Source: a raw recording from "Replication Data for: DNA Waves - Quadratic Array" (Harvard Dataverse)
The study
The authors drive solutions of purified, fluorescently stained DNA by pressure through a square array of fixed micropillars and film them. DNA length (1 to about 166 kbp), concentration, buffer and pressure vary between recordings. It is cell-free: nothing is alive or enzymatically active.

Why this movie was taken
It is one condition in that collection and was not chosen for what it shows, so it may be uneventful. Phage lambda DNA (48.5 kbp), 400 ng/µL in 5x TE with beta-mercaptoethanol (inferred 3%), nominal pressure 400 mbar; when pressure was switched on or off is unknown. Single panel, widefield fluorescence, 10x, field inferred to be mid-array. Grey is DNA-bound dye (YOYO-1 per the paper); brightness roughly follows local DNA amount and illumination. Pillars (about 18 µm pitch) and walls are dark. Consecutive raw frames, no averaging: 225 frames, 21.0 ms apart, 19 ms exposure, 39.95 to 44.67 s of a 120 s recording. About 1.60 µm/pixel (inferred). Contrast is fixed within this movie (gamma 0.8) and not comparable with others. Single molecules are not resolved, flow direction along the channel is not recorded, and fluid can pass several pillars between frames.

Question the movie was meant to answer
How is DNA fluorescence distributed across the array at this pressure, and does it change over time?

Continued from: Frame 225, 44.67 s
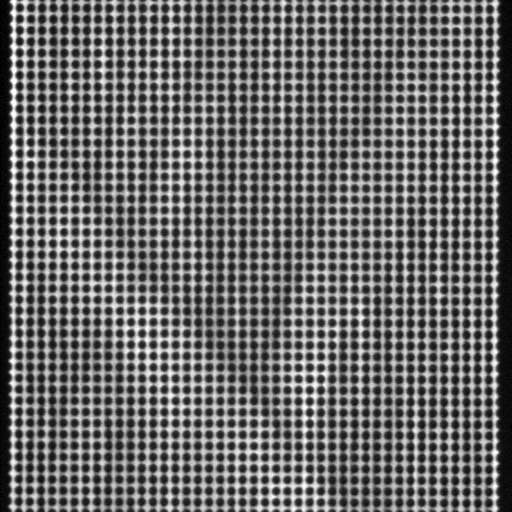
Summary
Pressure drives crowded lambda DNA coils, about four times above their overlap concentration [PMC10893274], past fixed pillars. The coils need about 1.4 s to relax [PMC10893274] but reach the next pillar within tens of milliseconds, so elastic stress can build up. At 39.95 s, DNA fills every gap, with only faint streaks along the lanes. These streaks change within about 0.1 s, far too fast for diffusion, and drift toward one end at roughly 1–2 mm/s, so the solution is flowing.

A DNA-poor band on the far side deepens until about 41 s, while the lanes toward the brighter wall gain about 7%. An oblique rich ridge with a poor leading edge then crosses at roughly 0.5 mm/s, peaks near 41.55 s and fades inside the field by 41.95 s. The lanes of the old poor band become DNA-rich until about 43 s. Beside the brighter wall a rich parcel passes at about 1.6 mm/s. Behind it a slow oblique front has appeared by about 43.2 s; a mirrored far arm enters at about 43.5 s, and the two form a V by 44.31 s. The V is still advancing and strengthening at 44.67 s.

Repeated elastic instability probably drives the fronts, because they move more slowly than the fluid features passing through them. Fluctuating upstream supply is not excluded, because brightness does not measure stress.

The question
DNA occupies the whole array throughout, without lasting empty zones, but its distribution is uneven and changes over time. Fine streaks turn over in about 0.1 s, while larger rich and poor regions develop over tenths of a second. The distribution goes from nearly even with streaks (39.95 s), to an oblique front (41.40 s), to weaker contrast (42.12 s; lengthwise bands at 42.82 s), to a V-shaped wave whose ridges are 15–20% richer than average (44.31 and 44.67 s).

The movie answers the descriptive question clearly for this field and these 4.7 s. It answers only partly for this pressure: two waves establish no rhythm, the brighter walls may reflect illumination or wider gaps, and the flow's direction is suggested by the drifting streaks and wall parcel but not recorded. In single recordings of the same field, 300 mbar shows streaks without crossing fronts and 2000 mbar shows strong criss-crossing waves, so 400 mbar appears to lie near the onset.

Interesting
1. *Mirrored arms forming a V (43.5–44.67 s).* Circular pillars give two mirrored wave orientations in other work [PMC10603618], and here both arms advance two to three pillars per 0.13 s once joined. I am confident of the shape and fairly confident that the arms are coupled. Varying pressure, DNA length and concentration, and comparing with a dyed Newtonian fluid of matched viscosity, would test whether elasticity drives it.

2. *A rich spot fixed at the same far-side pillars.* It stands out in every part of this recording, and at the same place in the recordings at 300 and 2000 mbar. A lasting irregularity such as a misshapen or partly blocked gap is therefore much likelier than a passing snag. It may also anchor the slow V-shaped boundary seen nearby around 41.6–42.9 s. Imaging those pillars at high magnification, flushing the array and reversing the flow would test this.

3. *Fronts, fluid and sheltered pulses moving at different speeds.* Fronts travel at about 0.5 mm/s, a wall-side parcel at 1.6 mm/s the same way, and weak pulses in the gaps between successive pillars hop the opposite way at roughly 0.6 mm/s. In similar arrays, DNA accumulates in such gaps and is shed [PMC10893274]; pulses passing from gap to gap could help couple pillars into waves. Confidence in the front and parcel speeds is good, and in the pulses moderate. Faster imaging of tracer beads with sparsely labelled DNA, with the inlet filmed too, would show which way fluid moves and whether DNA crosses lanes.

